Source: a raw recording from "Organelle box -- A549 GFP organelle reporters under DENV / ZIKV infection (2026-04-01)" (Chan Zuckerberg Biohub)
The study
Live A549 human lung adenocarcinoma cells, each well carrying one GFP-tagged organelle marker (SEC61B, TOMM20, EEA1 or CLTA), were imaged in 3D on a spinning-disk confocal, uninfected or infected with dengue or Zika virus. For CLTA there are two wells per condition: 17 Zika, 18 dengue and 17 uninfected fields.

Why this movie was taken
It is one of many routine fields in a time-course collection, not chosen for what it shows. Left panel: GFP-CLTA, a marker for clathrin-coated vesicles, as a maximum projection that may not span the whole cell depth (gamma 0.7, fixed contrast; the brightest parts can saturate). Right panel: one plane of label-free phase, reconstructed from brightfield. Scale 0.352 µm per pixel. Four frames, at 0, 6, 12 and 18 h after the first; filming began a few hours after virus was added, exact delay and dose not given. No channel reports which cells are infected. Cells can move, divide or detach unseen between frames; bleaching, drift and focus are uncorrected. Fields of one well may overlap and are not independent replicates.

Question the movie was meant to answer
Do the distribution and brightness of the clathrin marker, or the cells' shape and number, change over 18 h in a Zika-exposed well, and do they differ from uninfected wells?

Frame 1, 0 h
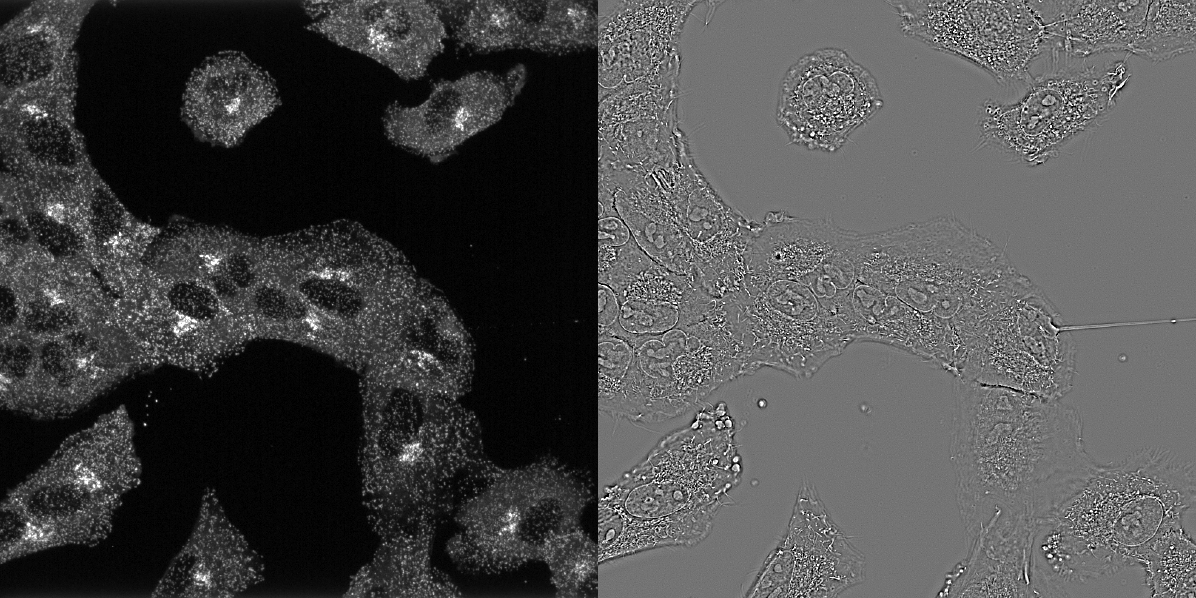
These A549 cells are running ordinary clathrin traffic on two fronts. GFP-tagged clathrin light chain A reports where triskelia have assembled into coats. The fine puncta scattered across each cell, out to its thin margins, are probably mostly coated pits and vesicles taking in receptors, with some coats on endosomes. The dense cluster beside most nuclei fits the trans-Golgi network and neighbouring endosomes, where clathrin packages cargo for lysosomes. The diffuse haze probably includes unassembled clathrin, and nuclei stand out as darker ovals; the puncta over them likely lie on membrane above or below, collapsed together by the projection.

In other work, Zika virus enters cells by clathrin-mediated endocytosis, replicates on remodelled ER and matures through the Golgi. With filming starting hours after virus addition, much of the first entry has probably passed, so the movie mainly tests whether later infection alters clathrin sorting or cell survival.

For now the cells look largely healthy: most are flat and spread, joined in a curving epithelial band with a few separate neighbours, and phase shows intact nuclei with nucleoli. A few cells carry vesicles or blebs at an edge, which is not specific to infection. Nothing here identifies infected cells, so this is an early reference rather than an uninfected baseline.

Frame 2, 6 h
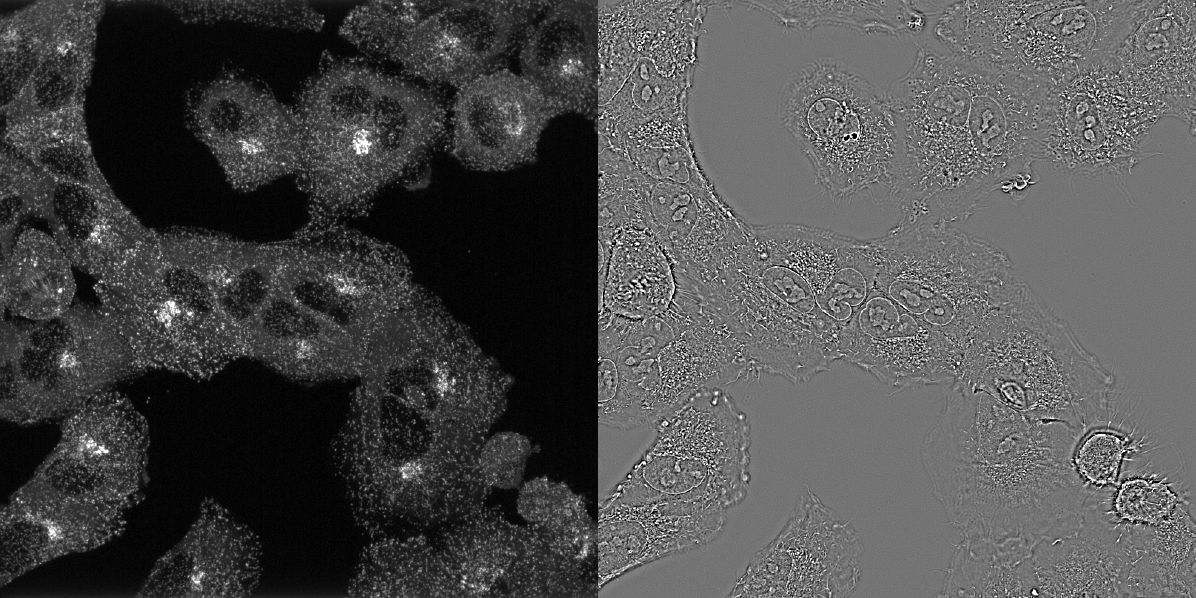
Over these six hours the A549 cells keep their clathrin organisation while they migrate, spread and divide, and cell cover rises from about 47 to 60% of the field. Most cells still have a compact juxtanuclear GFP-CLTA cluster and puncta out to their margins, so neither Golgi-endosomal sorting nor the supply of surface coats has visibly collapsed.

The clearest cell-cycle event is in a cell that has rounded within the band at its far end. Its nucleus and bright cluster are gone, and GFP-CLTA forms short aligned fibres near the cell centre. It is probably in mitosis, with clathrin on its spindle: in HeLa cells, tagged CLTA moves onto spindle microtubules, where clathrin is a core part of a complex linked to spindle stability (PMC7875487).

Two small round cells now sit side by side near the band's lower end, ringed by fine fibres and lacking an obvious bright cluster, close to where a flat cell with a cluster lay before. They are probably its daughters finishing mitosis, but detaching or dying cells remain possible.

Above the band, a broad cell with two touching nuclei beside one cluster now reaches down to it through a punctate process, closing part of the gap. It may be binucleate or two overlapping cells; six-hour sampling cannot trace its origin.

Growth and motility explain these changes without invoking Zika.

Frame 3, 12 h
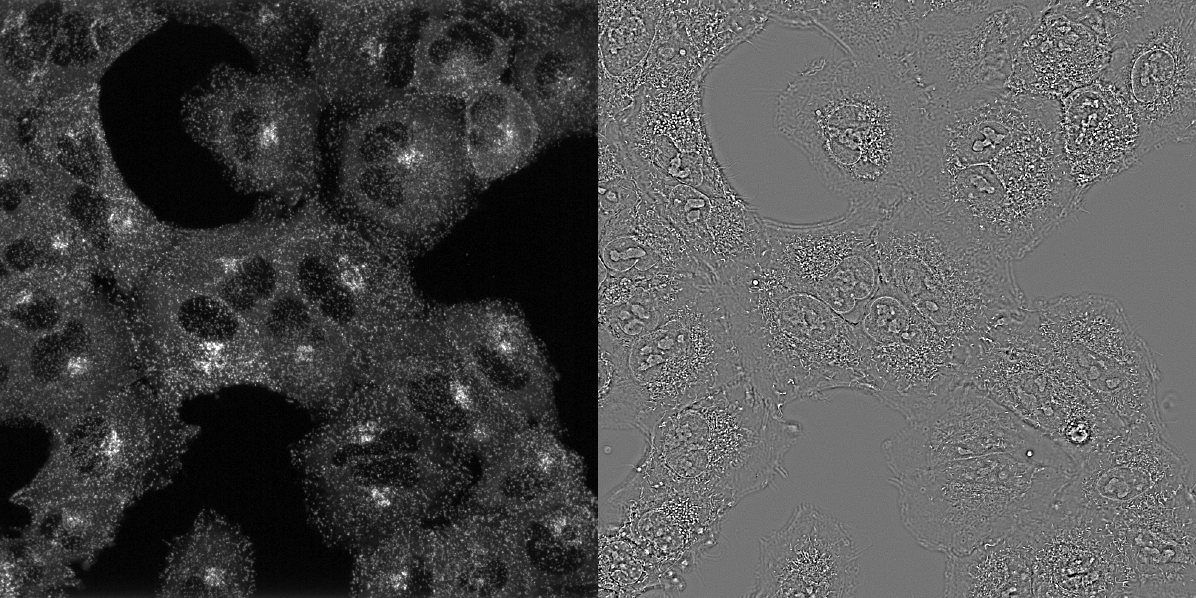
The A549 sheet is becoming denser, and the clathrin system is keeping pace with it: cells now cover about 73% of the field, up from 60%. They have spread into much of the open space and joined the separate upper cells to the band, leaving an upper gap of about 2,800 µm². The sheet's side of this gap is a smooth concave edge, probably under actomyosin tension, though actin is not labelled. The formerly lone cell facing it has a spiky, spreading margin instead.

Where the two round cells sat, flat cells with intact nuclei and bright juxtanuclear GFP-CLTA clusters now lie. If these are the same cells, they were daughters that re-spread and rebuilt their Golgi, which favours division over death. The rounded cell at the band's far end has likewise given way to flat neighbours, consistent with mitosis having finished, though neither lineage can be traced.

The upper two-nucleus cell still has one cluster beside its paired nuclei, so binucleate is now likelier than overlap.

The brightest clusters have dimmed since 0 h, but those in uninfected fields dim too, to a smaller degree, so bleaching, thinner spread cells or focus could account for much of it. Surface puncta persist, and nothing visible suggests widespread virus-induced cell death.

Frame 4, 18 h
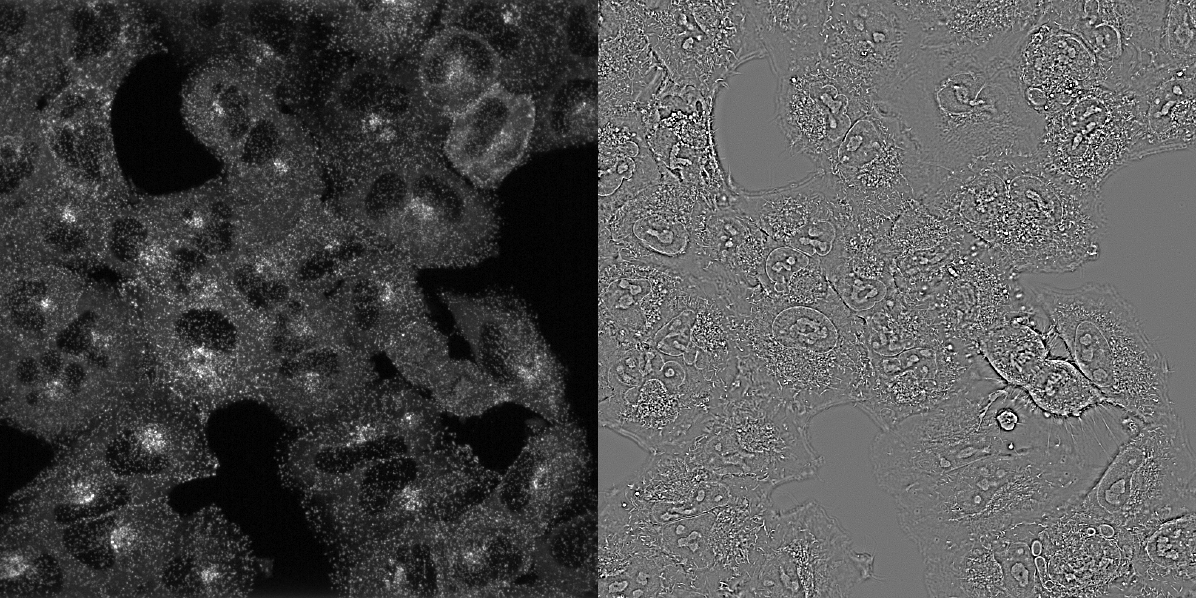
Proliferation and crowding still dominate this culture, and most interphase cells keep their clathrin organisation. Cells cover about 79% of the field, the central band holds more, closely packed nuclei, and the upper gap has halved to about 1,400 µm². Beside it, two cells lie where one cell was, each with its own nucleus and cluster, so that cell probably divided.

Lower down, two compact, apposed cells lack a strong cluster and hold on by retraction fibres. They are probably new daughters that have not yet re-spread or rebuilt their Golgi; cell stress is possible, but similar pairs occur in uninfected fields.

At the upper right, a compact cell remains in interphase: it has a nuclear outline with nucleoli, and its GFP-CLTA cluster has stretched into a dimmer ribbon along the nucleus. Its cytoplasm was already about 1.5 times brighter than the field's 6 and 12 h ago, so it is probably thick or expresses more label, and its bright rim fits label seen through a steep edge.

The two-nucleus cell apparently keeps its single cluster, supporting binucleation. A left-edge cell holds several rounded compartments, at least two with nucleolus-like bodies, so a fragmented nucleus is likelier than vacuoles. A cell near the bottom is now edged by clear vesicles. Neither feature is specific to Zika, and any infection has not visibly stopped growth or dismantled clathrin traffic here.

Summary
A549 cells use clathrin at two main sites. Coated pits at the surface take in receptors, and coats at the trans-Golgi and endosomes sort cargo for lysosomes. GFP-CLTA fits both throughout, as scattered puncta and a juxtanuclear cluster in most interphase cells.

At 0 h the cells form a curving band with separate neighbours and open space. By 6 h the cells have moved and spread, and a two-nucleus cell reaches the band. One rounded cell has lost its nucleus outline and bright cluster and shows aligned clathrin fibres, probably a mitotic spindle; a pair of small round cells are probably daughters. By 12 h flat cells with clusters occupy those places, consistent with re-spreading and Golgi reassembly, although lineage is untracked. By 18 h the sheet is denser and the upper gap has halved since 12 h; two compact cells held by retraction fibres are probably another new pair. Growth, migration and division explain most of the change.

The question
Partly answered. Cell cover rises from 47 to 79% of the field, and nuclei from roughly two dozen to over forty by eye, with probable divisions and no widespread rounding or loss. Three uninfected fields fill in similarly (45 to 76%, 45 to 73%, 59 to 74%).

Clathrin distribution is broadly preserved in all four frames. The brightest clathrin signal falls by about a third here over 18 h, against 21–25% in the uninfected fields and 24–31% in two other Zika fields. Relative to each field's own cytoplasm, the brightest clusters barely change here, and the changes in Zika and uninfected fields overlap. Puncta per area fall 16% here and 9–12% in uninfected fields. Bleaching, focus and crowding could each contribute, saturation hides part of the 0 h brightness, and a few fields cannot establish a small Zika effect. With no infection marker, effects confined to a few infected cells remain possible.

The lack of collapse does not argue strongly against infection: in A549 cells given a high Zika dose elsewhere, rounding became detectable only around 24 h after infection and detachment was complete near 60 h (PMC9431523). Dose and exact delay here are unknown.

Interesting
1. The two-nucleus cell seems to keep one clathrin cluster beside or between its nuclei from 6 to 18 h. This could mean failed cytokinesis or cell fusion, followed by its centrosomes and Golgi gathering at one site. Confidence is moderate; frequent imaging with membrane, centrosome and Golgi markers would test it.

2. The rounded cell at 6 h shows aligned GFP-CLTA fibres and no bright cluster. Clathrin on spindle microtubules, known from tagged CLTA in HeLa cells (PMC7875487), would explain it, with the Golgi dispersed. Confidence is moderate; DNA and tubulin labels with full-depth imaging would test it.

3. At 18 h a left-edge cell contains several small dark compartments, at least two with nucleolus-like bodies, and a cell near the bottom is edged by clear vesicles not seen there at 12 h. The first is more likely a fragmented or lobed nucleus, perhaps after faulty division; overlapping nuclei are possible. The second could be blebs, macropinosomes or virus-associated vacuoles. Confidence is low. DNA and lamin staining, Zika envelope or NS protein staining, and blinded counts across control wells would test this.

